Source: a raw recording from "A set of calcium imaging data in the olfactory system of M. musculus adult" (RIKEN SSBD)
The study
Two-photon GCaMP imaging in living adult mice at several levels of the olfactory system (sensory neuron cell bodies, their axon terminals in glomeruli, mitral/tufted cells), comparing activity during nasal airflow and during odors at several dilutions.

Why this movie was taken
It is one recording of the odor and dilution collection, here jasmone 1:100 (dilution inferred from the file name). The mouse is tracheotomized, with artificial sniffing at one cycle per 0.6 s (inferred). GCaMP3 reports calcium in olfactory bulb mitral/tufted cells, probably their dendrites in glomeruli (inferred). Both panels show the same 509 x 509 µm field. Left: gray fluorescence. Right: dF/F against the mean of 48-53 s; black no change, red +30%, yellow +80%, white +150% or more, blue -25%, cyan -50%. 88 frames, 0.429 s apart, cover 39.9 to 77.3 s of an 81 s recording. Odor times were not recorded; onset is inferred at about 55 s, offset unknown. Limits: 3-frame running mean, spatial blur, no motion or bleaching correction, offset not subtracted; single sniffs are not resolved and fast flicker or banding may be aliasing.

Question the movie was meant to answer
Does mitral/tufted cell calcium change around the time of the odor and, if so, where, in which direction and for how long?

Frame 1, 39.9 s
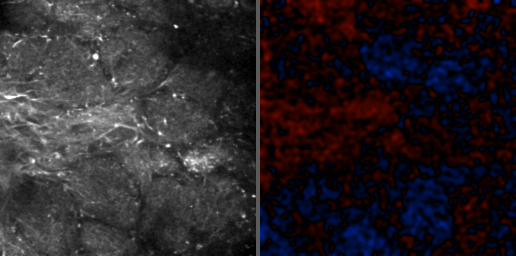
The mitral and tufted cells of this olfactory bulb are at pre-odor baseline, about 15 s before the inferred jasmone onset. Their primary dendrites probably make up the finely mottled, rounded territories roughly 100 µm across, which fits glomeruli, with darker gaps between them. A band of bright fibers runs between these territories and is probably dendrites coursing past them.

From other work, sensory neurons expressing the same odorant receptor converge on the same few glomeruli and release glutamate onto mitral/tufted dendrites, while periglomerular and other local interneurons inhibit them. GCaMP3 therefore reports the calcium outcome of both drives. Airflow alone can also excite sensory neurons mechanically, so artificial sniffing may keep some glomeruli active without odor. Jasmone will test which glomeruli gain calcium, which lose it, and for how long.

No strong response is present: calcium signal differs only weakly from the 48-53 s reference. Several glomerulus-sized patches sit slightly below it, while the fiber band is slightly above. The patches' match to glomerular size suggests that ongoing activity differs between glomeruli, perhaps through airflow drive. The broader elevation along the fibers could instead be slow drift or bleaching, which are uncorrected, so a single frame cannot settle it.

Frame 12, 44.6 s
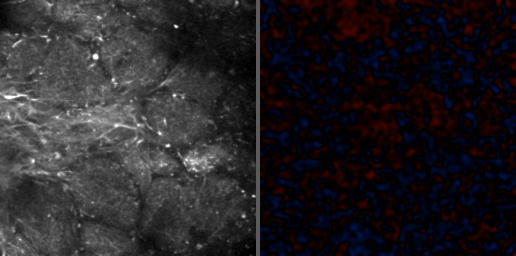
The mitral/tufted network is still in its pre-odor state, and its small calcium differences are short-lived and local to individual glomeruli. One large glomerulus above the fiber band stays about 3-4% below reference through 41.6 s, then returns to it by 42.5 s. A bottom-edge glomerulus starts low, rises about 6% above reference at 42.5 s and is slightly low again by 44.6 s, while a top-edge patch peaks weakly around 42.5-42.9 s.

Because neighbors change at different times, whole-field bleaching or drift cannot explain these patches. Dendrites sharing a glomerulus probably fluctuate together through shared sensory input and local inhibition, perhaps paced by artificial sniffing, although aliased sniff signals or small focus shifts could contribute.

The fiber band's excess does not simply fade: it nears zero by 41.2 s, returns weakly around 41.6-42.0 s and 43.3 s, and is near zero in between. That waxing and waning does not fit slow, steady bleaching. Any jasmone response must therefore outlast or exceed these faint swings.

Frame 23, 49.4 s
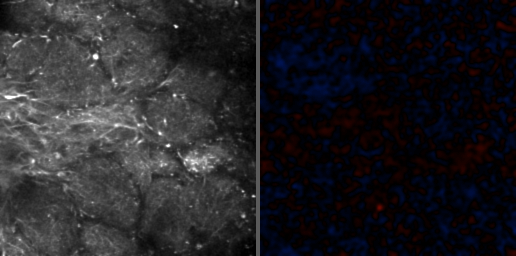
The mitral/tufted network remains in its pre-odor state, with its calcium signal wavering around baseline rather than climbing. The dendrite-rich fiber band dips a few percent below reference at 45.5-45.9 s, is slightly above it at 46.3 s, dips again at 47.2 s, returns by 47.6 s, dips at 48.5-48.9 s and recovers by 49.4 s, as large glomeruli above it fall slightly low. Such repeated reversals argue against bleaching and suggest that the band's earlier excess was one more swing.

These broad zones cross glomerular borders, so sniff-locked activity or tissue pulsation, aliased by the slow scan, probably explains them better than independent changes in each glomerulus; this weakens my earlier reading of local dendritic activity.

More confined signals are a small spot in an upper glomerulus, raised from about 45.5 to 48.1 s, and a bottom-corner patch that peaks near 46.8 s at about 8% and is gone by 48.5 s. Both could be brief spontaneous or airflow-driven dendritic calcium, but neither persists.

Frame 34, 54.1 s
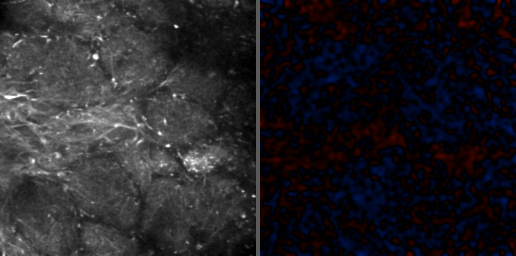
The mitral/tufted network is still at its pre-odor baseline, and its small calcium swings look rhythmic. The fiber band alternates around reference: below at 50.2 s, above at 51.1 s, near it at 51.5-51.9 s, above at 52.4 s, below at 53.2 s and back near it at 54.1 s. Tissue above it often swings the opposite way.

The band's peaks come roughly 1.5 s apart, as a 0.6 s sniff would when sampled every 0.429 s. The rhythm's phase also shifts steadily down the field by about three quarters of a cycle, as expected if one synchronous sniff signal meets a scan that reaches lower rows later. The opposed bands therefore need not mean opposed activity. Averaging should shrink such a rhythm about fivefold, so the band's swings of 2-3% probably hide sniff-locked changes near 10%. Airflow-driven calcium could underlie it; sideways tissue movement is under 0.1 µm, though movement in depth remains possible.

One bottom-edge glomerulus rises weakly at 50.2 s and more clearly to about 8% at 52.8 s, then returns to baseline by 54.1 s. Its confinement favors dendritic calcium, probably airflow-driven. No lasting odor-like response has begun, so jasmone must produce something that outlasts these cycles.

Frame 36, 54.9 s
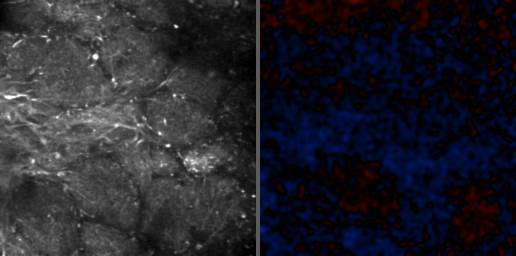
The mitral/tufted network is still at its pre-odor baseline, and its calcium changes remain within the range of the earlier swings. The fiber band, near reference at 54.1 s, turns low in its upper part at 54.5 s and across most of its width by 54.9 s. This dip comes about 1.5 s after the last one, so the sniff-linked rhythm explains it without odor-evoked inhibition.

Two glomerulus-sized territories below the band look weakly raised beside low neighbors, but the lower-central one is only about 1% above reference and the lower-right one about 3%, no more than their earlier scatter. The tissue between them is 3-4% low and a bottom-edge glomerulus about 5% low, again within pre-odor limits. The contrast follows glomerular borders, so airflow-driven dendrites may contribute, but nothing here requires odor input. The top-edge tissue brightens by about 3%, as it has before. A jasmone response would have to exceed these few percent and persist.

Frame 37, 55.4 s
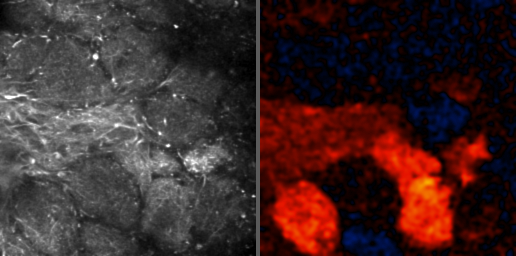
Jasmone has probably now engaged the bulb: mitral/tufted dendrites in a few glomeruli gain calcium abruptly, far beyond the sniff-linked swings. The lower-left glomerulus and one right of lower center rise roughly 30-35% within one frame step. A territory joining the latter to the fiber band rises about 20% with them, as does the bright-spotted cluster to its right a little more weakly. If the averaging is centered, the true jump falls mostly in the next scan and is about three times steeper.

The sharp borders fit receptor-specific sensory axons releasing glutamate onto dendrites that share a glomerulus. The fiber band rises more modestly, by about 13%, perhaps because it carries dendrites of both responding and silent cells.

The lower-central glomerulus between the responders and the lower-right one stay within a few percent of baseline, so neither shares the jump. The right-middle and bottom-edge glomeruli are 3-5% low; lateral inhibition is possible, but similar dips occurred before odor.

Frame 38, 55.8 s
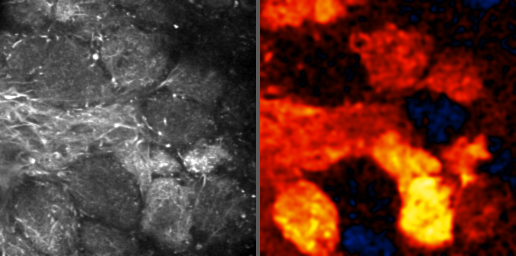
Jasmone drives mitral/tufted dendrites in more glomeruli, and the early responders strengthen. The lower-left glomerulus reaches about 50% above reference and the one right of lower center nearly 80%, while the connecting territory and fiber band also climb. Top-edge tissue now joins at roughly 33-40% and two upper-right glomeruli at about 20%.

This delay may not be biological. Responses at 55.4 s began below a roughly horizontal boundary, so calcium probably rose mid-scan, after the upper rows had been sampled; the running mean then staggered the onset.

The response remains selective: the large upper-left and lower-central glomeruli stay near baseline beside strong responders, as expected if their receptors detect jasmone poorly. The right-middle and bottom-edge glomeruli stay 3-6% below reference while neighbors rise. Inhibition, probably through periglomerular or other local interneurons, could hold them down, but so could reduced airflow-driven input, and the dips are still no larger than some before odor. The lower-right glomerulus rises only to about 14%.

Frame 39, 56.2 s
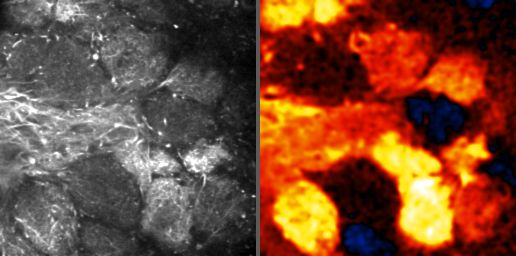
Jasmone's excitation of mitral/tufted dendrites is still building, and glomeruli now differ in timing as well as strength. The glomerulus right of lower center leads at roughly 105% above reference, while the lower-left and top-edge territories reach about 70-80%. The left fiber band climbs more than its right end, probably because it carries more dendrites from responding cells. The lower-right glomerulus doubles to about 28%.

The running mean can turn one abrupt rise into a three-frame ramp, so this growth need not mean buildup over several sniffs. It does not explain why the small upper-right glomerulus, with its tapering bundle, doubles its response from about 21% to 45% while its larger neighbor gains less, from 22% to 31%. Their sensory inputs or local inhibition probably differ in time course, although sniff phase could add to it.

The upper-left and lower-central glomeruli gain only 4-7%, perhaps partly through out-of-focus light, while a small round glomerulus at the upper-left territory's left end begins a weak rise. The right-middle and bottom-edge glomeruli stay low without deepening much, which fits modest inhibition or lost airflow drive; their duration will test this.

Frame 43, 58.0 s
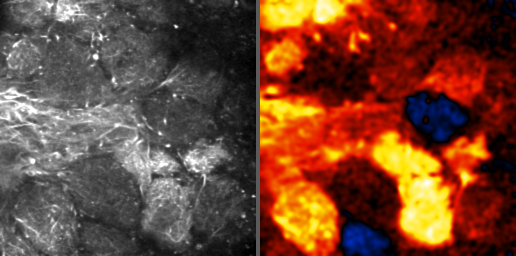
Jasmone's response is now splitting into sustained, transient and delayed glomeruli. Mitral/tufted dendrites right of lower center hold calcium near 100% above reference, and the top-edge territories also stay high. The larger upper-right glomerulus, the lower-right one and the small upper-right one all lose half or more of their gain after 56.7 s, to roughly 14%, 14% and 25%, while the lower-left glomerulus and fiber band decline more modestly. Because neighbors remain active, bleaching or odor removal alone cannot explain this; receptor adaptation or growing local inhibition probably contributes.

A small round glomerulus at the left end of the upper-left territory emerges clearly at 57.1 s and reaches about 55%. Its half-rise trails that of the top-edge tissue just above by roughly 0.8 s, more than averaging or scanning should create between such close rows, suggesting late sensory recruitment or release from inhibition. A top-edge patch farther right climbs later still, to about 20%.

The right-middle and bottom-edge glomeruli now deepen to about 6% and 11% below reference and become more uniformly low. The suppression is therefore sustained, but its duration does not separate interneuron inhibition from lost sensory drive. Elsewhere, mitral/tufted suppression usually came with reduced glutamate input (PMC8059884).

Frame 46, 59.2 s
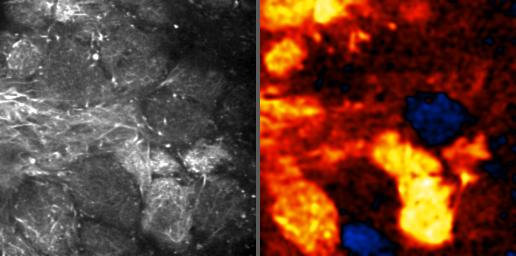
Jasmone's response is narrowing to fewer glomeruli. Mitral/tufted dendrites in the small upper-right glomerulus lose about half of their remaining calcium gain, falling from roughly 25% to 12% above reference, mainly between 58.4 and 58.8 s. The larger upper-right and lower-right glomeruli drift toward baseline, while the lower-left glomerulus and fiber band decline gradually. The glomerulus right of lower center still holds near 90-100%. The late-starting small round one stays up near 60%, slightly stronger, and the late top-edge patch farther right rises a little to about 25%. Odor removal could contribute, but time courses this different point to glomerulus-specific receptor adaptation, input or inhibition.

The right-middle and bottom-edge glomeruli remain suppressed with little further deepening. The right-middle one stays low even as the adjacent small upper-right glomerulus fades, so that neighbor is probably not its main source of inhibition. Interneurons driven by the sustained responders could maintain it, as could a lasting loss of airflow drive.

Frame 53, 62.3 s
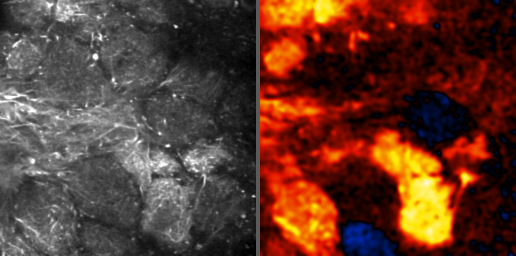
Jasmone's strongest excitation persists while part of the suppression begins to lift. The right-middle glomerulus recovers gradually, its deficit shrinking from about 6% to 2-4% and becoming patchy by 62.3 s, whereas the bottom-edge glomerulus stays clearly low, near 11%. This divergence argues against a single bulb-wide inhibitory signal or a uniform loss of airflow drive. The glomerulus right of lower center still holds near 85%, so if its interneurons suppressed the right-middle glomerulus, their output is probably weakening; returning sensory input or inhibition from other, fading responders could also explain the recovery.

The late-starting small round glomerulus now declines to roughly 45%, the lower-left glomerulus and fiber band continue their slow fade, and the connecting territory slips slightly. Receptor adaptation is a likely cause. The late top-edge patch farther right does the opposite, reaching about 35% near 60.1-60.5 s before easing to 28%. A thin process beside the bright-spotted cluster stays raised as the cluster fades, so it probably belongs to a still-active cell.

The small upper-right glomerulus brightens near 61.0-61.4 s but fades by 62.3 s, so it has not resumed a sustained response.

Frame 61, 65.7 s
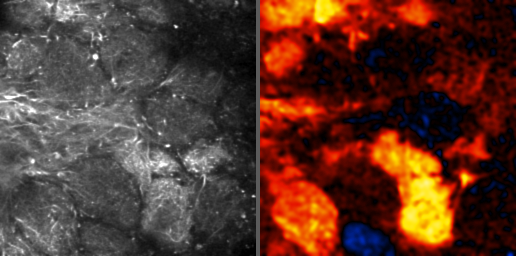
Mitral/tufted dendrites are slowly losing calcium in most responders, but the main response outlasts 10 s. The glomerulus right of lower center stays near 75-90% above reference, while the lower-left one slips to roughly 45% and the small round one to just under 40%. With no abrupt, shared fall there is no clear sign of odor removal; gradual receptor adaptation or inhibition, perhaps with some bleaching, fits better. The top-edge patch farther right instead strengthens to about 37%, so decline is not universal.

The right-middle glomerulus remains 3-4% low through 64.4 s and becomes weaker and patchy around 65.3 s, so its suppression is lifting slowly rather than ending at once. The bottom-edge glomerulus stays firmly low, supporting local control of suppression.

Along the fiber band, the left end stays raised while the lower edge of its right part slips just below reference by 65.3 s. Those dendrites probably belong to weakly driven cells, though the shallow dip, like the patchy lows in the upper and lower-right glomeruli, is within the range of sniff-linked swings.

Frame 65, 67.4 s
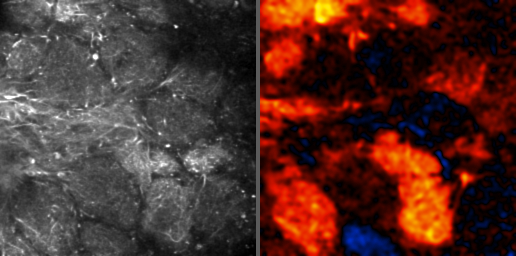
The jasmone response may now be ending: mitral/tufted dendrites in the strongest responders lose calcium together after holding nearly steady through 67.0 s. By 67.4 s the glomerulus right of lower center drops from roughly 80% to 47% above reference. The connecting territory, bright-spotted cluster, thin process and lower-left glomerulus fall in the same frame step, while the top-edge territories barely change. As at onset, the lower rows change first, which a shared event arriving mid-scan would produce. Odor removal, with loss of sensory glutamate drive, now explains this better than gradual adaptation, and would put the odor at roughly 12 s; a sniff-linked dip remains possible until the upper responders follow.

The bottom-edge glomerulus stays suppressed, so any release from inhibition lags. The right-middle glomerulus wavers between about 3% and 1% below reference, so its suppression is nearly gone but not yet reversed. The small upper-right glomerulus brightens from 67.0 s, possibly disinhibition, but it did so briefly near 61.4 s too.

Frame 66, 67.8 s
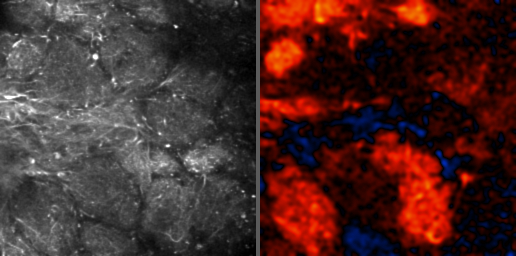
Jasmone's drive is probably being withdrawn: mitral/tufted dendrites in the main responders lose calcium for a second step running, beyond a brief sniff-linked dip. The glomerulus right of lower center falls from about 47% to 29% above reference, the connecting territory and lower-left glomerulus decline less, and the left top-edge patches now follow, the brightest falling from about 60% to 36%. Loss of sensory glutamate release followed by calcium clearance fits this, although the running mean may spread a sharper fall over several frames.

The ending is not uniform. The small round glomerulus and the top-edge patch farther right strengthen modestly to about 40%, perhaps through lingering input, released inhibition or sniff phase. The small upper-right glomerulus fades again, so its brightening was not sustained disinhibition.

The bottom-edge glomerulus becomes less deeply suppressed, from about 11% to 6%, and the right-middle one edges just above reference, as expected if responder-driven interneurons are quieting, but one step is not recovery. Lower parts of the fiber band drop slightly below reference, either after-inhibition or another sniff-linked swing.

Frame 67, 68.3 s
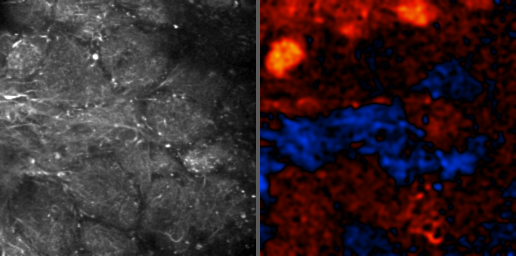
Jasmone's drive has almost certainly been withdrawn: mitral/tufted dendrites in the main responders lose most of their remaining calcium. The glomerulus right of lower center falls from roughly 30% to 10% above reference and the lower-left one to about 8%. The three-step fall matches the running mean's width, so input probably stopped abruptly. A curved process in the former stays brighter, near 18%, perhaps from slower calcium clearance.

The fiber band, connecting territory, bright-spotted cluster and small upper-right glomerulus now fall below reference. Because several were excited earlier, post-odor inhibition or afterhyperpolarization is plausible, although a sniff-linked swing may deepen the band's dip.

The right-middle glomerulus instead rises about 7% above reference, consistent with release from inhibition, while the bottom-edge one stays about 5% low.

The left top-edge territories fade, but the small round glomerulus climbs to roughly 45% and the top-edge patch farther right stays high. Scan delay could postpone their fall but not cause the rise, so lingering sensory input or disinhibition is likely.

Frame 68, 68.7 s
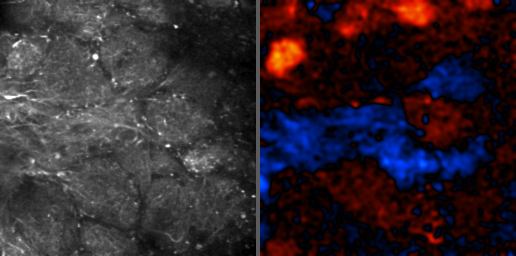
Jasmone's excitation has now mostly cleared, leaving an after-suppression in some mitral/tufted dendrites. The glomerulus right of lower center and the lower-left one return close to reference, with only the curved process still raised in the former. The connecting territory and bright-spotted cluster instead sink further, to roughly 10-13% below, with spots in the connecting territory beyond 20%, and the small upper-right glomerulus also deepens to about 7% below. The fiber band stays low.

This dip follows tissue borders and is deeper than the pre-odor swings, so a sniff-linked rhythm alone explains it poorly. The strongest responder has not undershot, which argues against afterhyperpolarization simply scaled to excitation. Local inhibition, or adapted sensory neurons giving less airflow drive, fits better, although residual calcium could mask an undershoot there.

The bottom-edge glomerulus now rises to near reference, and the right-middle one is about 8% above it. Their recovery as the main responders quiet fits responder-driven inhibition, but sensory drive returning once the odor is gone would have the same timing. The small round glomerulus and the top-edge patch farther right remain high, so their activity outlasts the shared fall.

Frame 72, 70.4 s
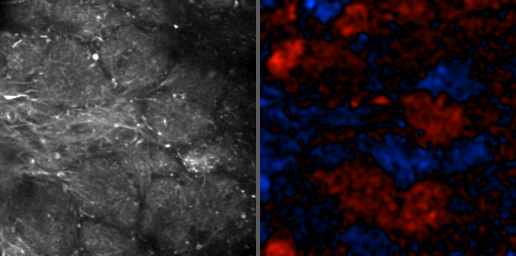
Jasmone's late activity is now running down, and the after-suppression is lifting unevenly. Mitral/tufted dendrites in the small round glomerulus fall steadily from roughly 40% to 16% above reference, and the top-edge patch farther right drops slightly sooner, to about 9%. The main responder lost more calcium in less time, so GCaMP3 kinetics alone cannot explain these tails; lingering sensory input or slowly fading disinhibition probably sustains them.

The connecting territory stays about 11-12% low through 70.0 s, then shallows to about 5% by 70.4 s along with much of the fiber band. That late step may include a sniff-linked swing, but the small upper-right glomerulus remains suppressed, which still favors local inhibition or reduced airflow drive.

The right-middle, lower-central and strongest-responder glomeruli settle about 7-9% above reference, and a lower-left corner glomerulus near 14%, perhaps through returning airflow drive or mild rebound. The bottom-edge glomerulus dips by about 5%, within its pre-odor swings, so its release from the much steadier odor-period suppression still holds.

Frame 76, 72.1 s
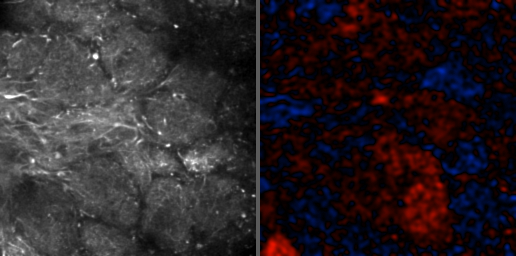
Jasmone's aftermath is largely resolving, with late excitation and part of the after-suppression ending at nearly the same time. Mitral/tufted dendrites in the small round glomerulus decline from about 14% above reference at 70.9 s to 4% at 71.7 s and near baseline by 72.1 s. This continues their earlier fall at a gentler rate, so whatever input or disinhibition sustained them seems to fade out rather than stop suddenly.

The connecting territory does the reverse: about 4% low at 70.9 s, it crosses reference around 71.3 s and reaches roughly 6% above by 72.1 s. Inhibition may be lifting or airflow drive returning, as the neighboring strongest responder also stays about 10% raised. Much of the fiber band follows, nearing reference by 71.7-72.1 s.

The small upper-right glomerulus and left-end fibers remain suppressed, and the bright-spotted cluster only shallows. Recovery is therefore local, as separate inhibitory circuits or adapted sensory inputs would predict. The right-middle and lower-central glomeruli lose about half of their mild rebound. The tissue begins to shift by about 1 µm after 71.3 s, so fine streaks along fibers are less trustworthy than whole-glomerulus changes.

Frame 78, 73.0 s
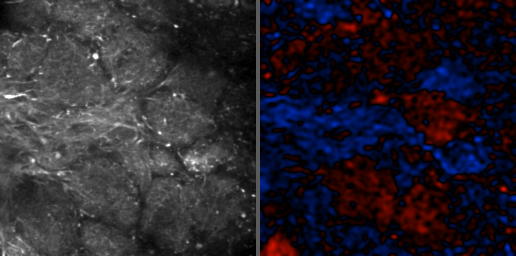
Jasmone's aftermath now overlaps with the renewed rhythm of the mitral/tufted network. The fiber band, near reference at 72.1 s, sinks to about 7% below across most of its width by 73.0 s, about 1.7 s after its last dip and close to the pre-odor interval. The connecting territory loses its gain with it and becomes patchy, so its recovery at 72.1 s was probably partly a sniff-linked upswing.

The right-middle and lower-central glomeruli strengthen modestly meanwhile, back to about 6-7% above reference. Because the right-middle one rises beside a falling band in the same scan rows, scan delay alone cannot explain their opposition. Airflow-driven dendrites peaking at different sniff phases could. The tissue has just shifted by about 1 µm, which may exaggerate contrast along thin fibers, and an accompanying focus change could affect fibers and neuropil differently.

The small upper-right glomerulus and bright-spotted cluster stay low through both swings, supporting a lasting after-suppression of more than 4 s. The strongest responder drifts down but stays about 6% raised, as does a corner glomerulus at lower left, near 15%, perhaps through airflow drive or rebound.

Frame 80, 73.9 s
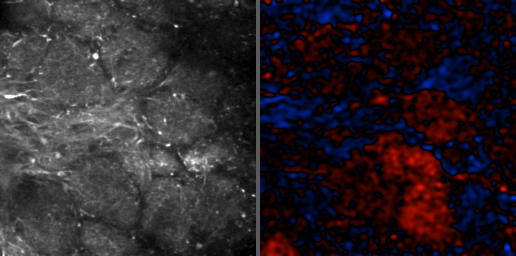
Mitral/tufted dendrites in two jasmone-responsive areas regain calcium about 6 s after the inferred odor end. The connecting territory switches from patchy and slightly suppressed to roughly 9% above reference, mostly by 73.4 s. The strongest responder brightens beside it, from about 6% to 12% by 73.9 s. This is far weaker than their odor response and little above their levels at 72.1 s.

The gain follows their borders, while the fiber band merely shallows toward reference and the lower-central glomerulus fades slightly. A scan-wide swing alone therefore fits poorly. Shared airflow drive returning to adapted sensory inputs, or release from local inhibition, could contribute; residual odor is also possible. The connecting territory last peaked about 1.5-2 s ago, so sniff rhythm may set the timing, and the running mean could stretch one brief rise across these frames.

The small upper-right glomerulus and left-end fibers stay low, while the bright-spotted cluster recovers most of the way. After-suppression thus still outlasts this renewed activity locally.

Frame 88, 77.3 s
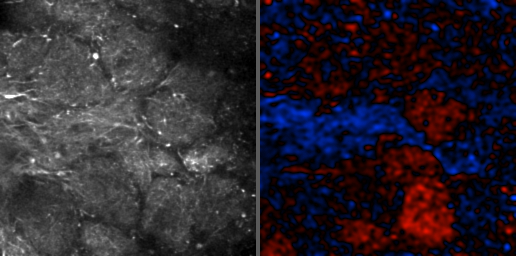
The bulb's jasmone response has ended, but its baseline has not fully returned. Mitral/tufted dendrites of the strongest responder hold roughly 8-14% above reference throughout, easing only slightly near 76.0-76.4 s, and the right-middle glomerulus stays a few percent raised. This is too long to be one brief rise stretched by averaging, so renewed airflow drive, disinhibition or residual odor probably sustains it.

The fiber band keeps cycling: low at 74.3 s, near reference at 75.2 s, low at 76.0 s, shallower at 76.4 s and about 10% low at 77.3 s. The connecting territory strengthens at 75.2 and 76.4-76.9 s and weakens between and after, so sniff-linked activity or movement probably modulates both. The lower-central glomerulus fades after 76.0 s, while the bottom-edge one, formerly suppressed, rises about 9% at 77.3 s; it swung as far before odor, so one frame cannot show rebound.

After-suppression in the small upper-right glomerulus largely lifts by 75.2 s, returning only weakly. The bright-spotted cluster falls low again, so its near-recovery at 73.9 s was not lasting.

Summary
Olfactory sensory axons excite mitral/tufted dendrites within glomeruli, and local interneurons inhibit them; GCaMP3 reports the net calcium outcome. Until 54.9 s these dendrites showed only weak swings, most clearly a rhythm near 1.5 s in the fiber band whose phase follows the scan, as aliased 0.6 s sniffs would. At 55.4 s jasmone probably arrived: calcium jumped in the glomerulus right of lower center, the lower-left one and the territory joining the former to the fiber band. Top-edge tissue followed by 55.8 s, a small round glomerulus about 0.8 s behind it, and a top-edge patch farther right later still. The strongest responder peaked near 105-110% above reference and stayed near 75-90% until 67.0 s, while others faded within seconds. The right-middle and bottom-edge glomeruli fell about 8% and 11% below reference, and the lower-central one changed little. Between 67.4 and 68.3 s the main responders fell together, probably at odor removal. Parts of the network then dipped about 10% below reference, while the small round glomerulus stayed active until about 71.7 s. By 77.3 s the strongest responder was still about 14% raised and the fiber band low.

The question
The movie answers the question largely. It clearly shows where calcium changes and in which direction: glomerulus-sized territories gain calcium at 55.4 s, and by 62.3 s strong responders, weak responders and suppressed glomeruli lie side by side. The main excitation lasts about 12 s, and the 68.7 s frame shows its collapse, with dips in some areas and persistent activity in others. Two further jasmone trials of the same field repeat the onset time, the selective map, the late risers, the shared fall and the after-suppression, so these are reliable and time-locked to the trial. Because odor times were not recorded and there is no air-only control, the link to jasmone, true latency and persistence after odor are inferred. Averaging and slow scanning hide sniff-level timing, and calcium decreases alone cannot separate inhibition from lost airflow drive. A tissue shift of about 1 µm near 72 s makes late fine detail less certain.

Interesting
1. The small round glomerulus starts about 0.8 s late, strengthens as others collapse, then fades out by about 71.7 s; the top-edge patch farther right rises even more slowly and also outlasts the fall. They could receive delayed sensory input or be held back by inhibition. I am confident of the timing, which recurs in the repeat trials, unsure of the cause. Recorded valve times, plus imaging of their sensory terminals, would test this.

2. The connecting territory and bright-spotted cluster fall 10-13% below reference at 68.7 s, whereas the stronger responder does not. Circuit-specific inhibition or adapted airflow input could explain this; after long odors elsewhere, glomerular habituation was mostly peripheral (PMC4585128). I am confident of the dip, but sniff rhythm complicates its duration. Stopping airflow, or blocking GABA receptors locally, could separate the two.

3. The right-middle and bottom-edge glomeruli are both suppressed during the response but recover differently: the first lifts slowly during odor, the second only at its end. They may have different inhibitory sources or lose different airflow inputs. Elsewhere, mitral/tufted suppression usually came with reduced glutamate input (PMC8059884), so inhibition of the dendrites themselves should not be assumed. Suppression is clear, though the right-middle dip is shallower in the repeat trials; its source is a guess. Simultaneous terminal and dendrite imaging, with selective silencing of interneurons, would help.

